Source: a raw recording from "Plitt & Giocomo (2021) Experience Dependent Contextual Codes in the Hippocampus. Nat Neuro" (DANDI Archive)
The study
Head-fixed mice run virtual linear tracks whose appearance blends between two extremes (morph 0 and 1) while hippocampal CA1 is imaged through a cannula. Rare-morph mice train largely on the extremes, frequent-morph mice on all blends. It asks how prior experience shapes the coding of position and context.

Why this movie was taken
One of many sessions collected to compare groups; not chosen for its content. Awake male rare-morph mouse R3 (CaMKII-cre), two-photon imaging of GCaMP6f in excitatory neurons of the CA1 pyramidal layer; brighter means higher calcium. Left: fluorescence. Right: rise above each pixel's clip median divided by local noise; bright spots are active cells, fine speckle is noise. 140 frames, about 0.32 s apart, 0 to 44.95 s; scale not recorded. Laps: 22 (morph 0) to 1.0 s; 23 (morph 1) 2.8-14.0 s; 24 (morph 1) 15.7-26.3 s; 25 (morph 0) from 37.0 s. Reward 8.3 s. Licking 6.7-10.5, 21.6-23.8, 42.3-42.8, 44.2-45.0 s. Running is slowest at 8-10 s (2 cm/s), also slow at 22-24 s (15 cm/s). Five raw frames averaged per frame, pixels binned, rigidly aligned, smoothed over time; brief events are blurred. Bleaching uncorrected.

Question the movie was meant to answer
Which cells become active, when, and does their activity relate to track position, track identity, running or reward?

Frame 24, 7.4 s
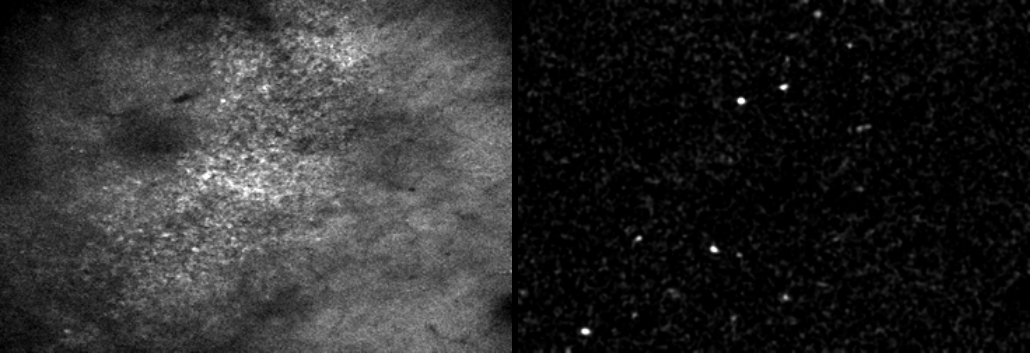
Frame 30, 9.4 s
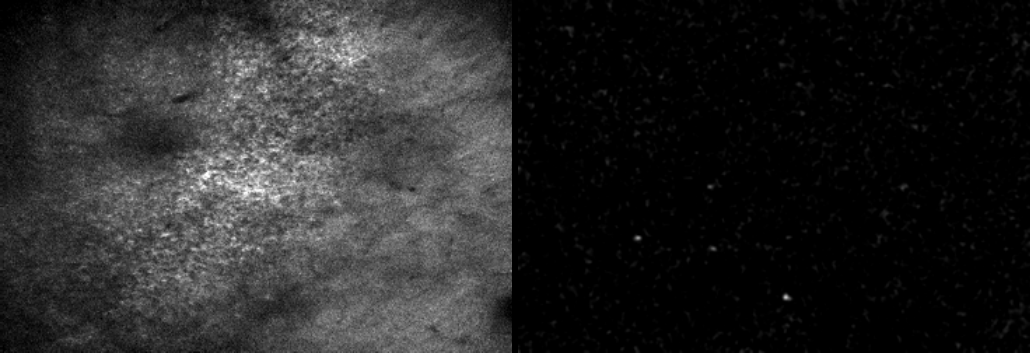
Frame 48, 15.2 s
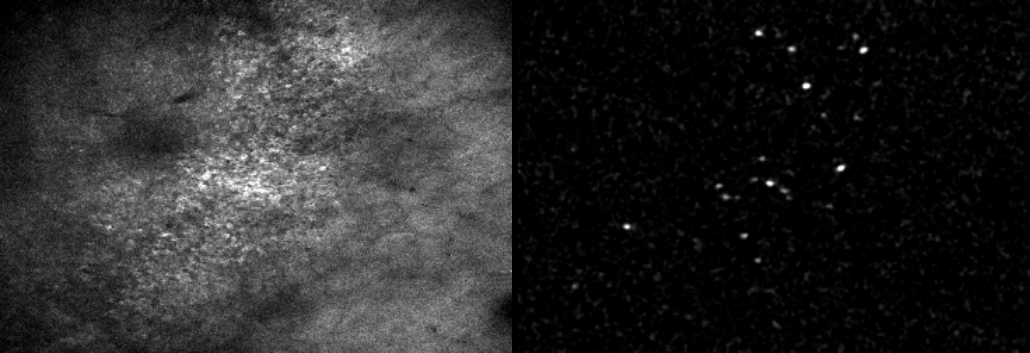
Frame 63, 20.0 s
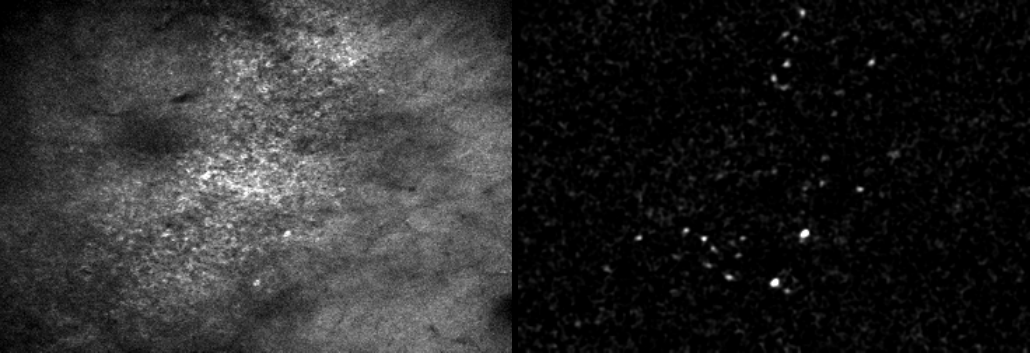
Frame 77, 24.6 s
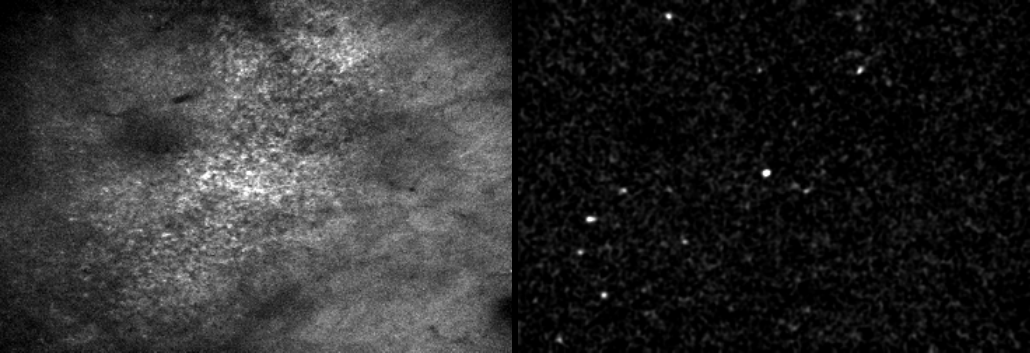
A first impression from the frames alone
Cells of the early morph 1 sequence seem to return in lap 25 at a much later place, so the maps may differ by moving fields as well as swapping cells. Seen: the near-flank spot that appears at 43.7 s and is strong at 44.3 s in lap 25 (morph 0) sits at the same place in the layer as a weaker spot at 4.9 and 17.8 s, each 2.1 s into laps 23 and 24 (morph 1). A lower-band spot at 43.3-43.7 s likewise overlies one at 3.6 and 16.5 s. The notes called lap 25 almost wholly new because they compared mainly matched positions. Known: global remapping can move a cell's field as well as silence it. Inference: some CA1 cells belong to both maps, with unrelated fields. Caveat: the layer is dense, so an immediate neighbour could pass for the same cell.

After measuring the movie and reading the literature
Some place cells reappear elsewhere on another track
A few memory-centre neurons that lit up at one place on a virtual track in two laps (3 of 64, with a fourth in doubt) lit up once at a distant place on a different track, much as textbook 'remapping' predicts, though a single lap cannot show that the new place is stable.

The test that would settle this, whether these cells fire at the same late place on other morph 0 laps, cannot be run: only one morph 0 lap covers those positions. What follows concerns single events there.

The reader proposed that two CA1 cells, active early in two morph 1 laps, return much later along the next morph 0 lap. One of the two is confirmed. Cell A fires at 109-131 cm in lap 23, 105-126 cm in lap 24 and 291-302 cm in lap 25. Its lap 25 footprint lies 0.4-0.9 px away with correlation 0.88-0.93, as good as 67 spot pairs that repeat at one place on morph 1. Cell B passes against lap 23 (1.4 px, r 0.80) but fails against lap 24 (2.9 px, r 0.49), so a neighbour is more likely. Two better examples were overlooked.

Relocation is a minority. Within one track 67 of 173 spots repeat at the same place; across tracks none of 173 or 176 does. Of 64 cells reliable on morph 1, four recur in lap 25, B included, against 1.5 expected (p 0.06). The reader's earlier note that lap 25 is almost wholly new stands.

Two controls disagree, and both are reported. With loose matching, distant returns are as common within a track (8 of 173) as across tracks (7 of 173), also in mice R2 and F1. With strict footprint matching in R3, cross-track returns are 7 of 173 and 5 of 176 (about 1 expected), while within-track returns are 4 of 173 (p 0.08), three from cells with a second field. The same mouse's other session agrees (4 of 124 and 4 of 67 across, 1 of 124 within). Thus some footprints do recur at unrelated places across tracks; this was counted in one mouse only.

Processing: averaging five frames, binning and temporal smoothing blur timing by about a second and can merge adjacent cells, which matters for B; they cannot make A's isolated events 200 cm apart. Alignment error is 0.15 px or less. A single plane cannot exclude an axially overlapping cell. Excerpting is the main limit: one lap cannot show a stable field.

The best account is ordinary global remapping with near-independent maps. Nearest known is PMC13092332, where CA1 cells with fields on two virtual tracks had essentially uncorrelated positions and near-chance overlap; PMC4749549 and PMC12933062 agree. Nothing substantive is left as new. The source paper could not be read.

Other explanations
1. Neighbouring or axially overlapping cell. For: the plane is single and cells dense; chance gives about 1 strict coincidence per lap pair, and a sideways jitter null cannot exclude a cell directly above or below. Against for A: sub-pixel centroid, r about 0.9. About 15% for A, 60% for B.
2. Sporadic out-of-field event or a second field, unrelated to the change of track. For: one event only in lap 25; loose same-track excess; one cell (y293 x200) fires near 130 and 425 cm in both morph 1 laps. Against: 3 of 4 strict same-track returns are such second fields, whereas none of the 12 cross-track returns is; A's lap 25 event is its largest. About 20% for A, overlapping with the main account.
3. Reward, lick or slow-running cell. A is silent at the reward and in the lick bouts at 6.7-10.5 and 21.6-23.8 s, and rises before the 44.2 s bout. Below 5%.
4. Processing artefact. See report; local shift 0.15 px or less, neuropil flat, events recomputed from the fluorescence panel. Below 3% for A.

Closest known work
PMC13092332 (Navratilova et al.; opened), nearest: two-photon CA1 on virtual tracks; cells with one field in each environment have essentially uncorrelated field locations (r = 0.08, p = 0.06), and the fraction with fields in both is near the expected product (0.72% above, not significant). Same phenomenon with many laps and proper cell extraction; differs in using familiar versus novel tracks. Nothing substantive is left as new here.
PMC4749549 (opened): CA1 calcium imaging, two familiar linear tracks, cells active in one or both, markedly different maps; freely moving mice.
PMC12933062 (opened): cells tuned in both arenas have map correlations and field shifts no different from random; two-dimensional arenas.
PMC10842170 (not opened, abstract): place fields more distinct between than within environments.

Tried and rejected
Local drift as the cause of B's offset: rejected, 0.1 px or less. Systematic forward shift: rejected, both directions occur. Reward or lick cell: rejected for A. My own first control, that distant returns are equally common within one track, did not survive strict footprint matching in R3. Re-use of reliable cells between laps: 0 of 64 (null 1.4). Matching cells between the two R3 sessions: not attempted, fields look different. Not possible: more morph 0 laps, source paper text.

